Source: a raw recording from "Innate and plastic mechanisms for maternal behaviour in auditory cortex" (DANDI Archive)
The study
The authors imaged calcium in excitatory or inhibitory neurons of the auditory cortex of female mice while playing pure tones, recorded pup distress calls, and calls morphed to be faster or slower. They ask how much of the cortex's sensitivity to pup calls is innate and how experience with pups and oxytocin shape it.

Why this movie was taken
It is one of many recordings, made to compare responses across mice and stages of maternal experience, and was not chosen for what it shows. This is a pup-naive virgin female at baseline, before co-housing with a mother and litter. Two-photon imaging in vivo, one grey panel: a calcium indicator (type not recorded) in excitatory neurons; a cell brightens as calcium rises with firing. Pup calls with changed intervals between syllables were played; the session name suggests call 71b, listed as a prototype. Sound times are not stored, so brightening cannot be tied to a sound. The clip is an excerpt (raw frames 1573-1806 of 2020), 232 frames about 0.26 s apart, 59.14 s. Running mean of 3 frames (0.8 s), light smoothing, fixed contrast; no motion or bleaching correction, so shifts of the whole picture or of focus are possible. Scale not recorded; the picture may be rotated or mirrored.

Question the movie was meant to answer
Which excitatory neurons, if any, change in brightness during playback of tempo-morphed pup calls in a naive female, and when?

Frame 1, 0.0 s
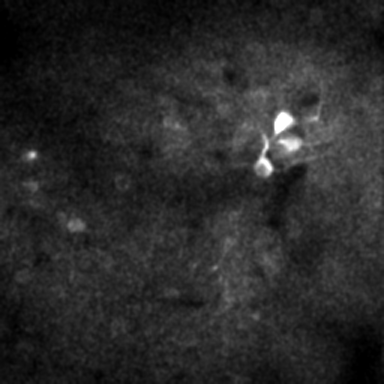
These are excitatory neurons of the auditory cortex in a living, pup-naive female, lying among a neuropil of dendrites and axons. When such a neuron fires, calcium enters through voltage-gated channels and binds the indicator; pumps and buffers then clear it over a second or so, so the signal reports recent spiking slowly and indirectly. In auditory cortex generally, excitatory responses to sound are sparse and held in check by inhibition. The experiment asks whether a female without maternal experience already has neurons sensitive to the syllable timing of pup calls.

At the start, indicator signal is concentrated in a cluster of three neurons. One soma saturates the display; the lowest has a bright rim around a dimmer centre, as expected when indicator stays out of the nucleus, and sends out a thick process, probably its apical dendrite. Thin neurites run beside the cluster. A few dimmer somata lie far across the field, one a faint ring, and most other cells barely stand out from the neuropil. The dark, sharply bounded gaps are probably blood vessels or their shadows.

One frame cannot separate firing from high indicator expression. The evenly filled, saturated soma may be overexpressing or unhealthy, and further calcium rises there would be hidden.

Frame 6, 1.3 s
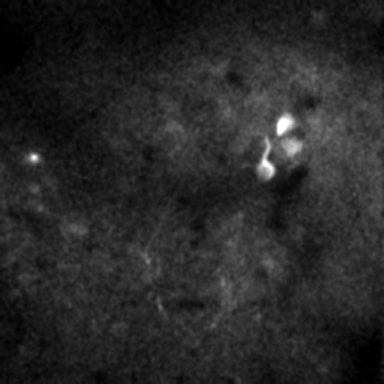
The three cluster neurons probably begin clearing calcium while the brain makes a small movement. The tissue slides by about a tenth of a soma width by 1.3 s, and in that second the faint ring-shaped soma is lost and thin processes, probably dendrites, come into view across the field. A small change of depth would do this, because thin structures are sensitive to axial motion of a few micrometres, whereas somata change relatively little (PMC7318612). Some of these processes could equally belong to a neuron that has just fired.

The cluster behaves differently from one cell to the next. The saturated soma shrinks to show a dimmer side, and its middle neighbour loses its bright crescent and looks rounder. Their fine neurites fade as well, as falling calcium would predict. The lowest neuron, however, holds its brightness and its thick process. A shared loss of focus should not spare one of three adjacent cells, so clearance probably contributes to the dimming. Saturation hides how much the brightest soma has lost.

No cluster neuron gives a convincing sign of new firing here.

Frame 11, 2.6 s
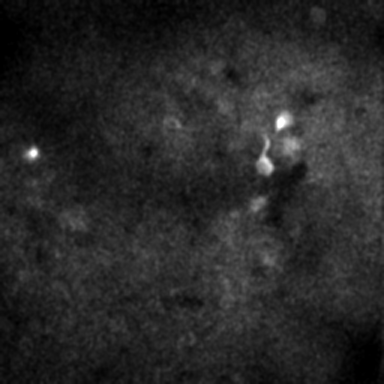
The isolated distant soma is probably the first neuron here to fire: it brightens in place from about 1.3 s and is near its peak by 2.6 s, a rise of the speed expected for spike-driven calcium entry. The dim soma nearest to it does not brighten with it, so a common change of focus is a weaker explanation. The structure beside the dark vessel-like gap, a small soma or thick process, brightens steadily from about 1.8 s and has not yet fallen; it is a second candidate.

The thin processes that appeared at 1.3 s fade between about 1.8 and 2.3 s as the tissue slides back. Return of the brain to its earlier depth would explain this, and so would calcium clearance, which is quick in thin processes. A faint round cell also shows near the far edge, so a small depth change cannot be excluded.

In the cluster, the brightest soma shrinks further and its round neighbour dims, while the lowest neuron keeps its process and begins to dim. This fits calcium falling after activity that began before the excerpt. None of the three shows a new rise.

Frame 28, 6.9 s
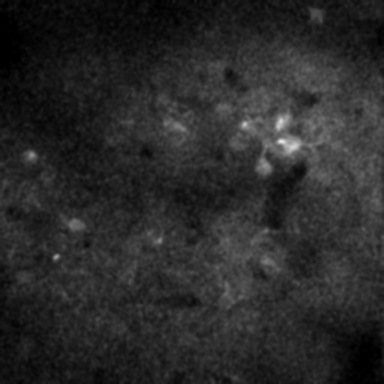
The middle neuron of the cluster probably fires near 6.9 s, together with a few neighbours. Its soma goes from a dim blur to bright and uneven between 6.1 and 6.9 s, and fine processes light up beside it, as a burst of spikes letting in calcium would do. A small round body on the other side of the cluster rises in the same half second, and an elongated structure brightens farther away. The lowest neuron keeps its shape and does not brighten. The tissue is unusually still here, displaced by only a few hundredths of a soma width, so shared input to several neurons is more likely than a change of depth.

Before this, the brightest soma, the middle neuron and the lowest neuron dim in place, losing half their signal in roughly two to four seconds, and the isolated distant soma fades on a similar course. Clearance after strong firing fits, since each keeps its position and outline. A distant soma meanwhile rises by about 3.8 s and then slowly declines, a separate candidate. The structure beside the vessel-like gap fades gradually after 3.3 s, completing a rise and slower fall.

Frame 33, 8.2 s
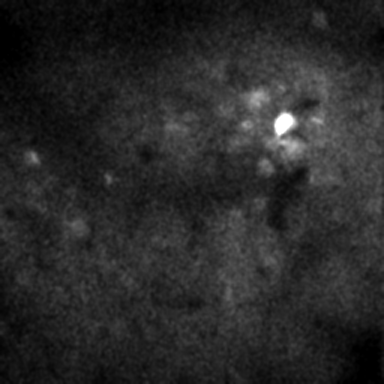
The saturated neuron of the cluster probably fires strongly again, joining a brief burst of activity among its neighbours. Its soma brightens in place from 6.9 to about 7.9 s and stays saturated with the tapered, filled shape it had at the start, so its peak is hidden. The tissue moves by only a few hundredths of a soma width during this rise, and the lowest neuron next to it does not brighten. Refocusing should have affected both.

The middle neuron and the small round body on the cluster's other side peak near 7.4 s, a small ring-shaped soma flashes with them, and a diffuse soma at the cluster's far side rises from about 7.7 s. The signal in the small body halves in about a second, and the middle neuron's nearly as fast, fast enough for calcium clearance after a short burst. The fine processes among these cells are clearest at 7.2–7.4 s and largely gone by 8.2 s, as thin processes clear quickly.

The brain begins to slide only at about 8.2 s, so movement may blur the last frames, but it follows the rise instead of causing it. The near-synchrony suggests shared input; what drove it is not shown.

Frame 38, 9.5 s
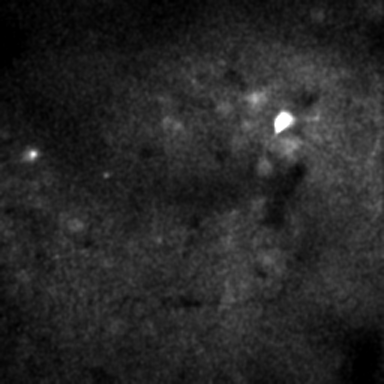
The saturated neuron remains loaded with calcium, and its neurites are probably lit by it. By 8.4 s its soma tapers to a point toward the middle neuron, and a bright spot with a fine neurite shows on its opposite side, joined to the soma by a thin process from 9.0 s. The same spot and neurite were lit at 0 s, when this soma was also saturated, and faded as it dimmed. They therefore probably belong to this cell or to a partner active with it, and the process did not grow. A sideways slip of about a tenth of a soma width near 8.4 s means that a change of depth could also have helped to reveal them.

The isolated distant soma is the candidate for new firing, brightening from 9.0 s into a compact, intense body after the slip is over. Spike-driven calcium entry would do this. A small profile in the tissue between it and the cluster shrinks to a dot, and the rounded structure beside the vessel-like gap peaks near 8.7–9.0 s and fades, so some movement in depth remains possible. The middle neuron stays diffuse, dimming slightly, with no new transient.

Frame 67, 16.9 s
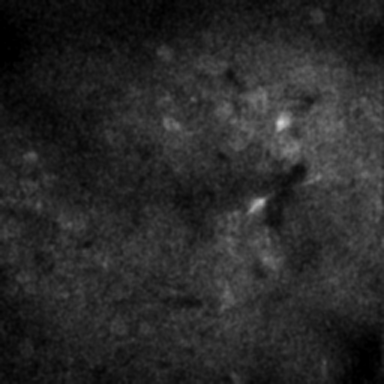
The spindle-shaped cell body beside the vessel-like gap probably fires: it is barely distinguishable from neuropil at 15.6 s and bright by 16.9 s, in place, a rise fast enough for spike-driven calcium entry. A thin process lights up across the gap, roughly in line with it, so both may belong to one neuron. The tissue slips slightly near 16.1 s and ring-shaped outlines near the cluster sharpen, so a small depth change may contribute; the decay has yet to be seen.

Before this, the saturated neuron holds its peak to about 10 s and then dims in place, reaching half its signal in about five and a half seconds, with its tapered outline intact. That is too slow for clearance after one brief burst, but fits a heavily loaded cell whose firing tails off; saturation also hides the start of the decline. The isolated distant soma peaks near 10 s and fades faster, so the two do not follow one common change of focus. The lowest neuron is lost by about 14.3 s as another round soma, far from it, rises and peaks near 15 s. The middle neuron stays diffuse. With the bright soma no longer saturated, a new calcium rise there would now be visible.

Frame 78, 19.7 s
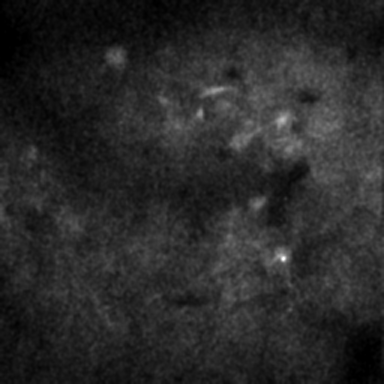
The spindle-shaped cell beside the vessel-like gap is probably clearing calcium after firing. Its signal declines over nearly three seconds in place while the tissue stays almost still until about 19.7 s. Its tapered ends are lost by 17.9 s and the process across the gap by 17.4 s, leaving a rounder body. Thin parts have more membrane per volume and should clear first, so this reshaping fits clearance, though a small change of depth could look similar.

In the cluster, a small round body lights up again where one flashed near 7.4 s: it rises at 17.2 s, peaks near 17.7 s and fades within about two seconds. The same small ring-shaped soma that flashed with it before brightens again too, so this is probably repeated joint firing.

From about 18.9 s several other cells rise together: an elongated soma with a thin process, probably a dendrite; a distant round soma; and a very bright spot on a cell below the gap. They start before the brain slips, so shared activity is the better reading. The spot's small size also suits a process cut end-on. The cluster's brightest soma, no longer clipped, dims slightly and shows no new transient.

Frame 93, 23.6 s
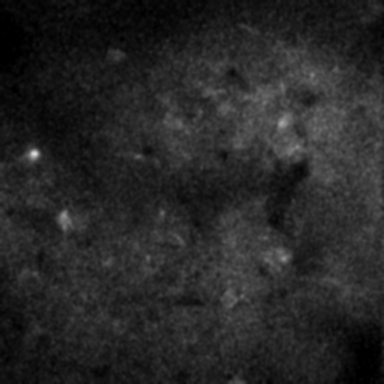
A pyramidal-looking neuron far from the cluster brightens as the brain slips by about a sixth of a soma width, so firing and a change of depth cannot be separated at its onset. At 19.7 s only haze lies there, but by 20.5 s its soma shows a bright tip, a rim around a dimmer centre (probably the nucleus) and a thin process from the opposite end, and forked neurites appear nearby in the same step. That joint appearance points to a new depth. Yet the soma goes on filling to a peak near 21.8 s, well after the jump, and then dims by 23.0 s while the tissue remains displaced, as calcium clearance would predict. Probably the neuron came into view and was also active.

The isolated distant soma is the clearer firing candidate. It is faintly visible throughout, then brightens in place from 22.3 to 23.6 s, while the pyramidal-looking neuron first dims and then holds steady. The cell with the bright spot below the vessel-like gap also rises again near 22 s.

The cluster's elongated soma and its process fade, and the brightest soma shows no clear transient.

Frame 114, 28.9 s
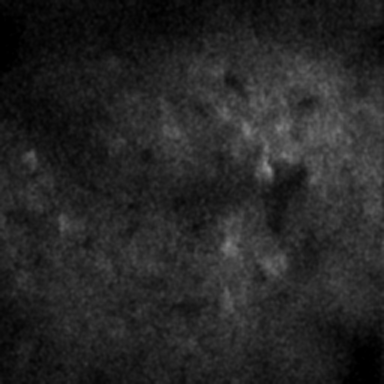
A neuron below the vessel-like gap probably fires near 27 s. Its soma is faint at 26.1 s and bright by 27.1 s, with a thick process lit toward the neighbouring bright-spot cell, and it then loses half its signal in a little over a second. A brief slip of the tissue at 26.6 s could have helped to reveal it, but the signal outlasts the slip. The bright-spot cell itself intensifies from 23.6 to 25.3 s and dims by 26.1 s in place, as brief calcium entry and clearance would predict.

The small round body in the cluster flashes for the third time, peaking at 27.9 s after peaks near 7.4 and 17.7 s. The intervals of 10.3 and 10.2 s are strikingly regular, and the body does not follow the tissue's movements. Repeated input is the likely cause; repeated sound is a natural suspect, but its timing is not recorded.

By 28.9 s the cluster's lowest neuron lights up at the gap's edge with its tapered soma and process, as the brain jolts by about a sixth of a soma width and other cells blur. Firing or refocusing could do this; its decay is needed.

The isolated distant soma dims by 25.3 s, more than the pyramidal-looking neuron nearby, supporting local calcium clearance.

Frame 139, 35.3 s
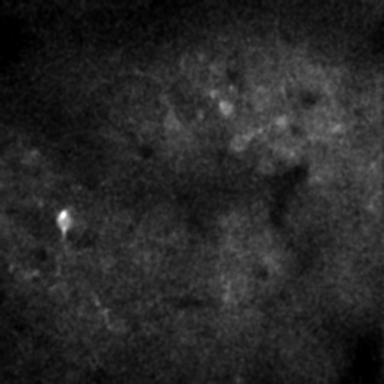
A compact soma above the vessel-like gap probably fires: it is faint at 29.4 s, intense by 30.7 s, then dims in place to 35.3 s, losing half its signal in about two seconds. A thin curved process lights up with it and fades first, as expected of a thin neurite. This cell is distinct from the small round body that flashed at 27.9 s, which lies beside it. A jolt of the tissue near 31.5 s comes after the peak and does not explain the rise.

The cluster's lowest neuron, at the gap's edge, was probably firing as well. By 30.0 s the jolt is over, yet the soma keeps its rim around a dimmer nucleus and its thick process, likely its apical dendrite; then both decline over several seconds, the process faster than the soma. Clearance predicts this, though a small change of depth could contribute.

Across the field, between 34.3 and 35.3 s, the pyramidal-looking neuron lights up again with a tapering process where only a dim, broad profile remained. An elongated soma with a process above the gap, last lit near 19.5 s, rises with it. The tissue hardly moves in this second, so the two were probably active together.

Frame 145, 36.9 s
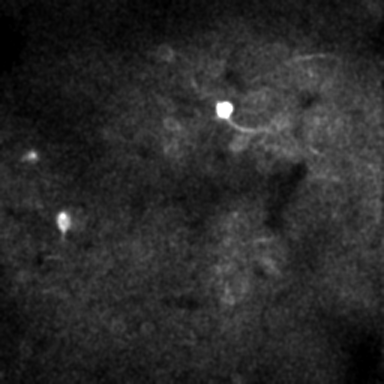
The compact soma above the vessel-like gap probably fires a second time. It brightens in place from 35.3 s and is saturated by about 36.4 s, a pace that accumulating spike-driven calcium would explain. A curved process, probably a dendrite or axon, lights up from it after the soma and is sharp by 36.9 s, along the course it showed near 30.5 s. Calcium filling a process already in the plane would look like this. The tissue moves by only a small fraction of a soma width, so a large change of depth is unlikely, though a small one could still help. Saturation now hides any further rise.

The elongated soma just below it loses its straight process after 35.8 s while its soma persists, again the thin part first. New fibres and ring-shaped somata come into view elsewhere, so either wider activity or slight refocusing is under way.

Across the field, the pyramidal-looking soma peaks near 35.8 s and stays bright while its long process shortens, and the isolated distant soma rises from 35.8 s. These neurons differ in onset by only about a second, which suggests a period of shared activity.

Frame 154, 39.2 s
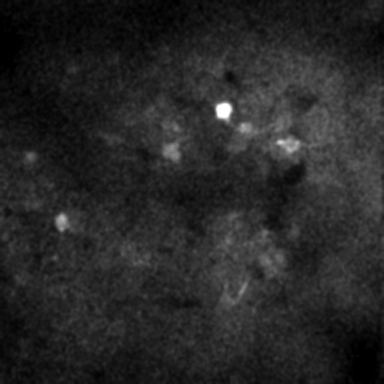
Several cluster neurons probably fire within about a second, each with its own course. The small round body beside the saturated soma's process flashes for the fourth time, peaking at 38.4 s, 10.5 s after its last peak and still close to its regular rhythm. The cluster's middle neuron follows: diffuse at 37.9 s, it is bright by 38.4 s and near its peak at 39.2 s, with the same intense edge it had in its burst near 7 s. A thin neurite beside the middle neuron comes and goes as it brightens, and a V-shaped pair of neurites shows below the gap by 38.9 s. The tissue is almost still, so shared input explains this better than a change of depth.

On the saturated cell's other side, a soma brightens by 37.4 s, then dims in place, halving in about two seconds. That fits calcium clearance, although its faint ring-shaped neighbour fades too.

The saturated soma hides any transient. Its process fades progressively from the far end while the soma stays bright, probably because calcium clears faster in the thin process; it need not have retracted. Across the field, the pyramidal-looking and the isolated distant somata dim, also consistent with clearance.

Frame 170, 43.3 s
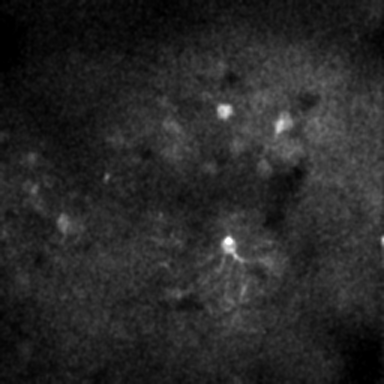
The neuron below the vessel-like gap that lit near 27 s gives the strongest firing candidate so far. Fine neurites converge faintly on its site near 41.5 s; its soma rises from about 42.7 s, and soma and a spray of dendrites are bright at 43.3 s. A burst of spikes that back-propagate into dendrites would admit calcium throughout the cell this fast. The thick process that lit in its first event lights again, so this is one neuron firing twice. The brain also jolts sideways by about a tenth of a soma width, most strongly at 43.0 s, so some refocusing is possible, but the jolt is already fading at 43.3 s while the cell stays bright.

The cluster's originally saturated neuron, faint for many seconds, brightens above the gap in the same step and with its tapered outline, as do small spots elsewhere. Shared network activity is likely, perhaps linked to the movement itself. The V-shaped neurites at 39.2 s lie among the first cell's dendrites and were probably part of it.

The compact soma above the gap dims in place until no longer clipped, and the middle neuron of the cluster fades to haze; slow calcium clearance could explain both.

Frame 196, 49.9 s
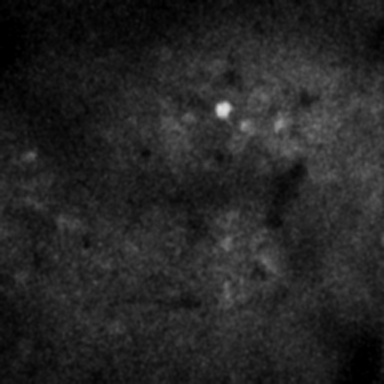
The dendrite-bearing neuron below the gap is probably clearing calcium after firing. Its somatic signal halves in about two seconds and leaves only a faint soma in place by 47.6–49.9 s. Its fine dendrites fade within about 0.7 s, well before the soma, as expected because extrusion acts faster in processes with more membrane per volume. The decline continues long after the jolt at 43.0 s, so it is not the reversal of that movement. A few neurite segments below it stand out again at 46.6 s without the soma, perhaps another cell's dendrites.

Other neurons follow different time courses, which one common movement explains less easily. The isolated distant soma brightens in place by 44.3 s, peaks near 45.1 s and fades by 49.9 s, another good candidate. The originally saturated cluster neuron dims gradually over several seconds without losing its shape.

The compact soma above the gap dims slightly, then rises again from 46.6 s, probably with renewed firing. The small round body beside it flashes for the fifth time, peaking near 49.2 s, 10.8 s after its last peak, and the small ring-shaped soma flashes with it. A slip of the tissue at 47.9 s precedes this and is over by then.

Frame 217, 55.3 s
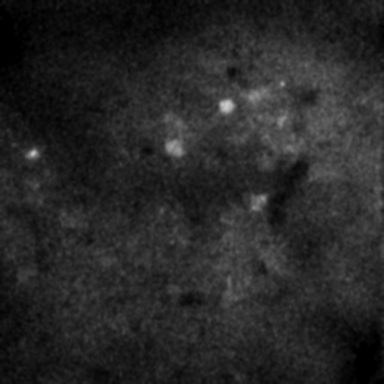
The compact soma above the vessel-like gap and the isolated distant soma probably fire together. Both are dim at 50.7 s and bright by 51.7 s, then lose half their signal in about two seconds each. The first again lights up its curved process, which shortens by 52.7 s and is nearly gone by 53.5 s while the soma stays bright. This repeats the sequence of 36–39 s and fits faster calcium clearance in a thin process. A small slip of the tissue near 50.9 s, with some blur, overlaps the start of the rise, but neither the long plateau nor the gradual decline follows it. The two cells are far apart, and the distant one has also risen without the other, so they probably share occasional input and are not strictly coupled. A small neighbour of the distant soma flashes with it near 52.2 s.

Another soma, between these two, rises in place from 53.5 s and is bright by 54.3 s as both dim, a reasonable separate firing candidate and at the site of the soma that lit near 37.9 s. By 55.3 s a soma at the gap's edge, a patchy cell and a bright point above it emerge together as the tissue shifts by about a sixth of a soma width, more suggestive of a depth change.

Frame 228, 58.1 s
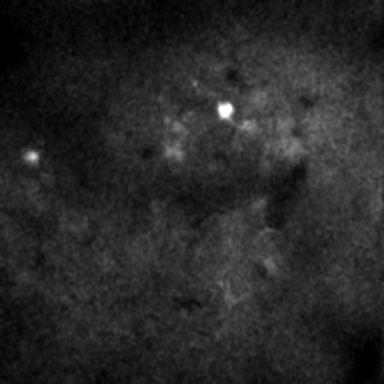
The compact soma above the vessel-like gap is probably firing again: it is dimmest near 56 s, rises in place from about 56.6 s and is saturated by 57.6 s. A thin process lights up with the soma, and a second neurite, perhaps its own, shows on the opposite side by 58.1 s. Somatic and dendritic calcium entry would look like this. The isolated distant soma again brightens with it, around 56.8–57.6 s, but dims by 58.1 s while the first stays saturated, so the two are not strictly locked.

The small round body along the first cell's process begins its sixth flash at about 58.1 s, close to ten seconds after the fifth began. Such regularity is hard to expect from spontaneous firing and would suit a repeated input, but sound times are missing, so it cannot be called a response to pup calls.

The soma between the compact and distant cells dims in place by about 56.3 s, at a pace fitting calcium clearance, then turns patchy. The gap-edge soma fades gradually over the whole interval.

Some movement continues: the tissue slides slightly, and V-shaped neurites below the gap sharpen by 58.1 s, near those seen around 39 s.

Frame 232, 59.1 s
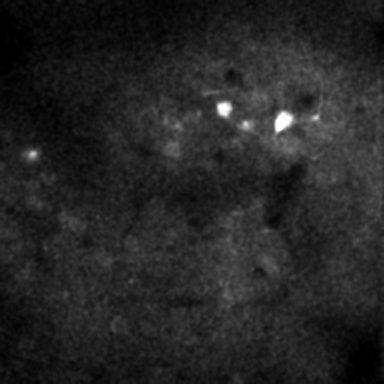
The cluster's originally saturated neuron probably fires again, the clearest event of this interval. Its soma is barely separable from haze at 58.1 s, shows a faint outline at 58.4 s, brightens first along one side by 58.6 s and is saturated and tapered by 58.9–59.1 s, at the site and with the shape it had at 0 s. A burst of spikes could load it with calcium this fast; the averaging spreads even an abrupt rise over about 0.8 s. The bright spot and curved neurite beyond it light up too, as they did when it was saturated at 0 and 8.4 s, so they probably belong to it or are active with it. The compact saturated soma and the gap keep their positions and outlines, which argues against a large movement.

Just before, the small round body peaks for the sixth time at about 58.6 s and the small ring-shaped soma brightens with it. Near 7 s, too, this pair flashed just before the same large neuron saturated, but they have also flashed without it.

A smaller depth shift remains possible, as a short fibre appears beside the compact soma and the V-shaped neurites blur. The clip ends before any decay, so firing here stays unconfirmed and cannot be linked to a call.

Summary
Spiking lets calcium into these excitatory auditory-cortex neurons and brightens the indicator; clearance then dims it, halving most signals in about one to four seconds. More than fifteen sites brightened at some time, but only a few at once above dim neuropil. Sparse activity is typical of awake auditory cortex: in rats, sounds drove high rates in fewer than 5% of neurons at any instant (PMC2214813).

At 0 s the three-cell cluster was lit, with one soma saturated. That neuron faded, rose again at 7–8 s, declined slowly after 10 s, rose moderately at 43.3 s and saturated again at 59 s. The cluster's lowest neuron lit again at 28.9 s. The compact soma above the vessel-like gap rose near 30, 36, 47, 51.5 and 57 s. The dendrite-bearing neuron below the gap lit at 27.1 s and more strongly at 43.3 s, its fine dendrites fading before its soma. A small round body in the cluster flashed six times, peaking at 7.4, 17.7, 27.9, 38.4, 49.2 and 58.6 s.

The tissue slipped repeatedly, but by no more than about a fifth of a soma width, and most cells rose and fell in place at their own times. Small depth changes probably altered thin neurites near 1.3, 20 and 55 s; they cannot explain all the somatic changes.

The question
The movie answers it partly. Several neurons change brightness, most convincingly the small round body, the dendrite-bearing cell (faint at 41–42.5 s, bright at 43.3 s, fading through 49.9 s), the recurring compact soma, and the original saturated cell. The small body repeats every 10.2–10.3 s on average, and a small ring-shaped soma often flashes with it, while the tissue's movement shows no such rhythm. Repeated playback would be a natural cause. Sound times are missing, however, so whether any change was evoked by a call, or by its tempo, is not answered. Spontaneous firing and residual movement remain possible for single events.

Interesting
1. The small round body may mark the pace of playback. A second naive-stage recording of this mouse has a weak period near 10.2 s in its neuropil, whereas recordings of two other naive mice have no clear one. Moderate confidence that the rhythm is real, low that sound causes it. Test: align its flashes to logged sound times and compare with silence.

2. The original saturated cell nearly disappears at 28.9 s and returns at 59.1 s with its tapered shape and neurite. This argues against constant overexpression and for prolonged bouts of firing. Moderate confidence. Test: a calcium-independent marker in the same cell, or targeted recording of its spikes.

3. The neuron below the gap lit soma and dendrites together twice, and at 43.3 s lost its fine dendrites first. This fits back-propagating spikes with faster clearance in thin processes. Moderate confidence; a jolt at 43.0 s leaves room for refocusing, or for firing linked to movement. Test: faster volumetric imaging with a structural marker and a record of the animal's movement.

